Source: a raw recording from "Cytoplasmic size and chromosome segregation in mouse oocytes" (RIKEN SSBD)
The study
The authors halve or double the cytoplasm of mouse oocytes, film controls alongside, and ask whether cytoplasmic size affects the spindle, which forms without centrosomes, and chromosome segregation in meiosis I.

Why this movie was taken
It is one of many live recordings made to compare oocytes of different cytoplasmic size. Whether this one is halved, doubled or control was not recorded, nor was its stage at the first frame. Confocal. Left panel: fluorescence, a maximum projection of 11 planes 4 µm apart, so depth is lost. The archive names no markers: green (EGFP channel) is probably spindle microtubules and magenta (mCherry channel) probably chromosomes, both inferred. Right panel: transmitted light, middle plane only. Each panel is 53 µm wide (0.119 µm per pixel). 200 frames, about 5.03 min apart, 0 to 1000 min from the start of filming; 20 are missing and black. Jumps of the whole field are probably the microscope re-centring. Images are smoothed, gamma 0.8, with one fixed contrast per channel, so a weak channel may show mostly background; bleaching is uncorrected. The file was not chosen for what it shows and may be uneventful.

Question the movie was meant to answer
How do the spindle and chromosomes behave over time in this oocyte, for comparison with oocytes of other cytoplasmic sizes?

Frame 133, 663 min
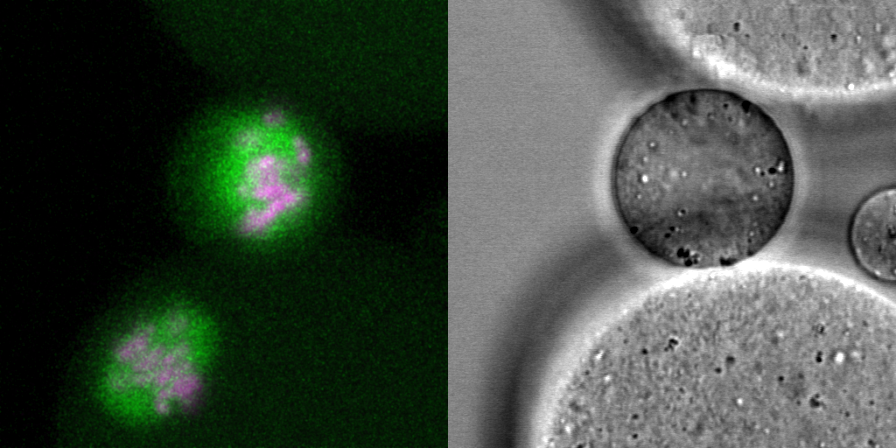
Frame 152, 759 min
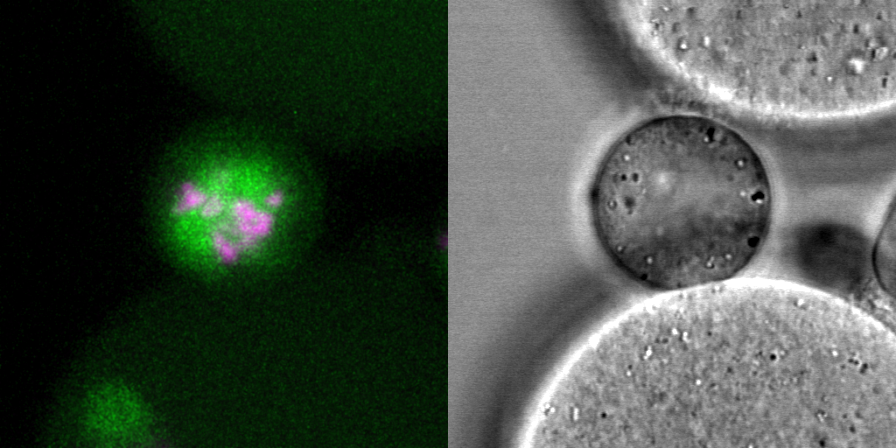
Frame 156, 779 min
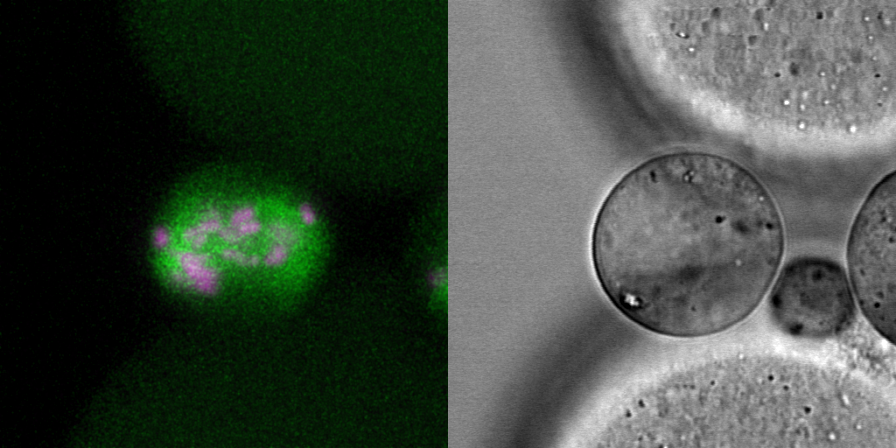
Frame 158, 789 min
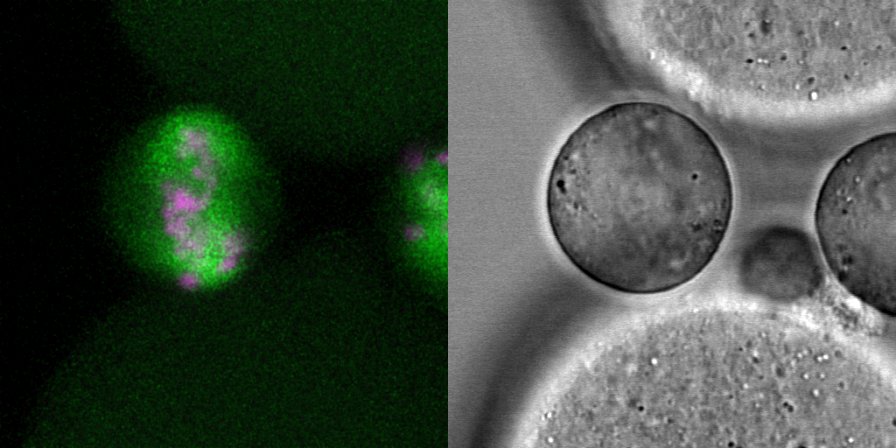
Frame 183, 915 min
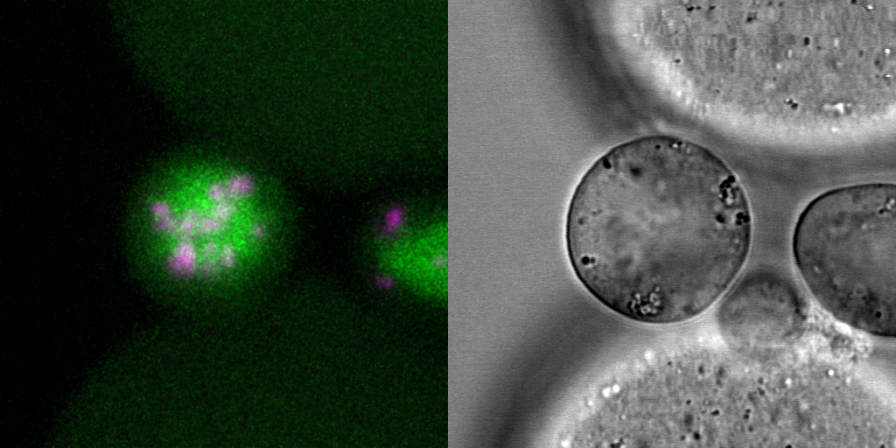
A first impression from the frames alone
A short plate with chromosomes parked at both poles, resembling either failed congression or an abortive anaphase. Seen: at 804-824 min a bright bar of chromosomes crosses the middle of a bipolar array. Two chromosomes sit at one broad pole and several form an arc in the other; the array looks like two microtubule-rich lobes on either side of the bar. By 844 min this view is gone and it is not recovered by 1000 min. Inference: either some chromosomes align while others stay attached to one pole, or a few separated while most stayed behind. Chromosomes already lay near both ends at 779-799 min, which favours failed congression, but the two-lobed array and its lengthening from about 13 to 22 µm leave a partial anaphase open. A polar body is normally regarded as a discarded cell, so its capacity to align chromosomes is notable.

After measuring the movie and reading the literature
One polar body's spindle stretches without dividing
In one mouse polar body, hours after it was cast off, the spindle appeared to stretch across the cell, held under half of its chromosome signal in a bar in the middle with the rest towards both ends, and then shortened again without the cell dividing.

The first polar body is usually treated as a discarded cell. The one followed here keeps microtubules and condensed chromosomes for about eight hours after anaphase I (supplied stills). All that follows concerns this single polar body. Why its chromosomes are arranged as they are is untested: the file has no kinetochore or cell-cycle marker and no separate depth planes.

The described arrangement is there in 5 of 5 usable frames from 804 to 824 min. A bar of chromosomes crosses the middle, with others towards each end. About 40-45% of chromosome signal is in the bar, 35% to one side and 15% to the other. A strict profile test did not score it; a relaxed one, chosen afterwards, did, with 0 of 61 metaphase control frames scoring. The microtubule signal is lower at the bar than in the mean of the two lobes, but against the weaker lobe only three of the five frames fall below every control.

It belongs to a longer episode. The array measures 14 µm at 759 min, 20 µm at 764 min and up to 22 µm afterwards, 15 µm by 844 min, and 18-20 µm again at 955-985 min. Its width shrinks as it lengthens, which favours a real change of shape. Against this, the focal plane shifts at the same moment and total green rises by 13% while red is steady, so the suddenness is not secure and projection may contribute.

I favour failed or fluctuating congression, as an inference. Some chromosomes lie off the main mass from 663 min and near both ends before the bar appears; no furrow is visible; and anaphase I in the same movie splits the whole set within a few frames. Mouse eggs in prometaphase II also send chromosomes to the poles, the nearest result I opened.

Some measurements point elsewhere. A bar-like group at 683 min in the supplied stills leaves room for alignment followed by scattering, as in arrested human cells. The green gap and apparent sudden lengthening suit an incomplete anaphase, known in rat eggs. Signal per isolated chromosome could not separate these.

One L47 polar body shows a similar arrangement by eye but no secure lengthening; two others were not testable. The source paper could not be read; its abstract does not mention polar bodies. This is chromosome misalignment of a known kind in a little-watched cell. The possible reversible elongation is the part worth following.

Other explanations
1. Loss of sister cohesion in a long arrest, about 15%. FOR: more than 4 h after anaphase I; arrested human cells scatter single chromatids while paired sisters stay at the equator, with spindle rotation; some beads in frames 164-165 hold about 0.02 of total red, near the 0.025 expected for a chromatid; peaks per frame rise from 8.6 to 13.4. AGAINST: isolated-spot medians do not fall (0.037 before, 0.041 during, 0.061 after); beads may be chromosome arms and more peaks may mean less overlap; no complete tight plate in the frames viewed.
2. Partial or abortive anaphase II, about 13%. FOR: apparently sudden elongation, green gap at the bar, dispersal; rat eggs show incomplete anaphase II. AGAINST: no two-group separation, no furrow, no decondensation, shortening, then re-elongation.
3. Projection or viewing angle makes the arrangement or the jump, about 10%. FOR: maximum projection, focal shift and 13% green rise at the jump. AGAINST: five consecutive frames while the body turns; width and length change oppositely; red total steady.

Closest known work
Nearest, PMC6680117 (opened, passages): live mouse eggs in prometaphase II move chromosomes to the poles, with syntelic attachments there. Same kind of arrangement; differs in being the egg, which goes on to align them, and in having kinetochore evidence. It calls the polar body 'deteriorating'. What is left as new: the same kind of arrangement in one polar body, with apparent lengthening and shortening of its spindle. PMC3149067 (opened, passages): chromosome scattering with some sisters still at the equator after long metaphase arrest, human mitotic cells. PMC7982476 (opened, passages): incomplete anaphase II with scattered chromatids in rat eggs. PMC12457643 (opened, passages): off-centre chromosomes fail to biorient in meiosis I with reduced Kif11. PMC3179692 (opened, no match for first polar body). Polar-body searches and a related one (31) found no live description of a partial plate in a polar body. That fresh mouse first polar bodies hold spindles is recalled, not tested here.

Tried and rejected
Integrated red per isolated spot to tell pairs from single chromatids: too broad even in controls (MI bivalents median 0.054, interquartile 0.035-0.078), undecided. Counting chromosomes by peaks: rise at elongation confounded by less overlap. Strict axial-profile test: no polar-body hits; relaxed version in a check chosen after that. Truncated stack as the whole cause: disfavoured by steady total red, not excluded for green, which rises 13%.

